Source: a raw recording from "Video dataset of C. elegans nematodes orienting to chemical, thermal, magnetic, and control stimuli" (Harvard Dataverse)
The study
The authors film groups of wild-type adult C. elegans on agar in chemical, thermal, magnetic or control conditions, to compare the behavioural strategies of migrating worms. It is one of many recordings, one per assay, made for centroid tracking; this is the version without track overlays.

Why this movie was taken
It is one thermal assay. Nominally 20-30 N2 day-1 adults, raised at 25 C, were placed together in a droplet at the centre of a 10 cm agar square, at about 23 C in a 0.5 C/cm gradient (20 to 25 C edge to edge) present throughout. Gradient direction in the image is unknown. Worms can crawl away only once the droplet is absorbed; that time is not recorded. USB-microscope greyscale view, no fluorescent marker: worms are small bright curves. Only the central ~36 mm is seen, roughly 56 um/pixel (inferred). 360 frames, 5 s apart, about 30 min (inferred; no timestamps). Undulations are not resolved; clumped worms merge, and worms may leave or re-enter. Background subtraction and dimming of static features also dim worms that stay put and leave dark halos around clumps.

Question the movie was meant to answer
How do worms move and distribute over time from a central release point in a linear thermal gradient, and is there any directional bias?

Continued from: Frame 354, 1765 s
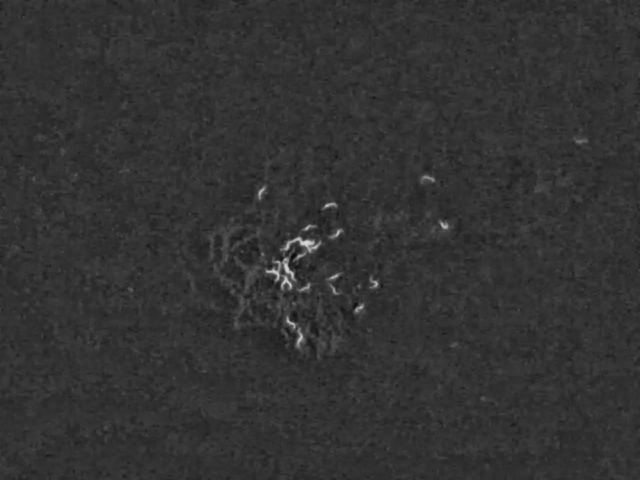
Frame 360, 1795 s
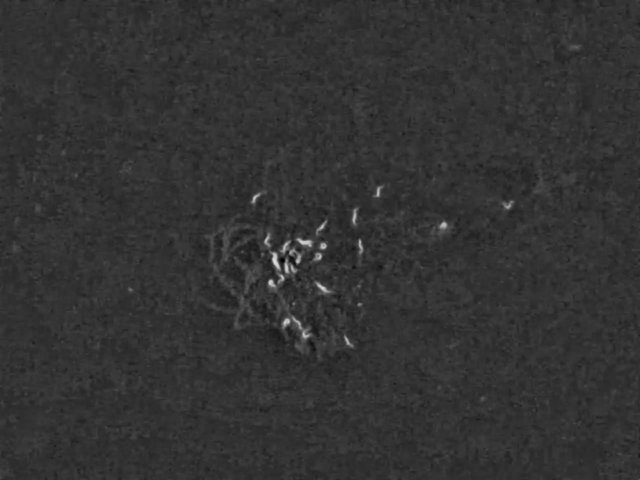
The knot is coming apart into individual worms, though most are not going far. By 1795 s, its core holds about six to eight mostly separable bodies lying side by side, with roughly 16 others free around or beyond it. Two worms beside the knot close into tight rings at the same moment, probably deep turning bends. A contact trigger is possible, but coincidence cannot be excluded.

Farther out, two worms meet around 1785 s, overlap at 1790 s and lie about 2 mm apart by 1795 s, again a brief contact. One intermediate worm runs from 9 to about 12.5 mm at up to 0.2 mm/s, then bends into a V, while its former partner stays put and curls. The runner crawls 5 mm at about 0.17 mm/s, mostly across the outward line, ending near 20 mm.

As the recording ends, late release and frequent turning have kept most worms within 5 mm, spanning at most about 0.5 °C across the group. The farthest worms share a side, but with the gradient axis unknown, thermotaxis remains untested rather than refuted.

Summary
Each adult worm crawls by undulating its body-wall muscles and reorients through reversals and deep bends. Other work shows that AFD neurons compare temperature with a cultivation memory to adjust such turns. Here, release dominated most of the half hour. The group drew into compact knots by 65 s, then splayed and folded back repeatedly until about 1200 s, with single worms briefly stepping clear and returning, so the worms were active but held, probably by residual liquid and perhaps entanglement. One worm was free from the start, reached nearly 19 mm by 515 s and left view after 720 s. A second left by about 770 s and reached about 19 mm at 965 s. Lasting loosening began around 1280 s. About a dozen bodies lay free at 1550 s, only eight at 1700 s when many linked up again, and about 16 at 1795 s, with roughly six to eight still in the core. Free worms crawled at about 0.1–0.2 mm/s, but frequent turns, many resembling omega turns, kept most within 5 mm.

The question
Partly. The movie shows how the worms moved and spread: long confinement, a few distant runs, then late release with local search (0, 965, 1490, 1650 and 1795 s). It does not settle directional bias. Both early leavers went out on the same side, and nearly all free worms beyond about 3 mm lie on that half of the field in the last three minutes. However, they are few, they turn often, their headings are mixed, and the earlier looping tracks run out on the other side. Most worms were free for under ten minutes, within a range spanning at most about 0.5 °C. In two no-stimulus control recordings of the same dataset worms also stay bunched and search near the release point, so the slow spread needs no gradient. Scatter was fairly even in one control but one-sided at times in the other. Single N2 worms can also hold a direction for tens of minutes without a stimulus (PMC3818405). With the gradient axis unknown, the skew could be thermotaxis, chance or an exit route from the wet patch.

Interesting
1. Escaped worms often came back. Clear bodies fell from 13–14 at 1650 s to about eight at 1700 s, though the amount of worm beyond about 2.5 mm fell by only one or two animals, so part of the drop was linking up near the centre. This could be area-restricted search, or attraction to moisture or cues left by the group. Individual returns are fairly certain, the cause is not. Move the group after escape, or release worms singly, and compare return rates.

2. Two worms 6–9 mm out met repeatedly and stayed close from about 1585 to 1650 s, separating by 1675 s. This might be contact-driven turning, chemical attraction or chance; confidence is low for one pair. Compare encounter durations with simulated paths, and test touch-defective and pheromone-deficient mutants.

3. Two early leavers reached about 19 mm, whereas most later escapees searched locally. The early leavers crawled no faster (about 0.1–0.17 mm/s along the path) and also doubled back often. This could reflect stable individual differences, time since release, or a biased sample, since only far-running worms stand out. Confidence is low with two animals. Retest identified worms singly, with and without a gradient, at higher resolution to score runs and turns.

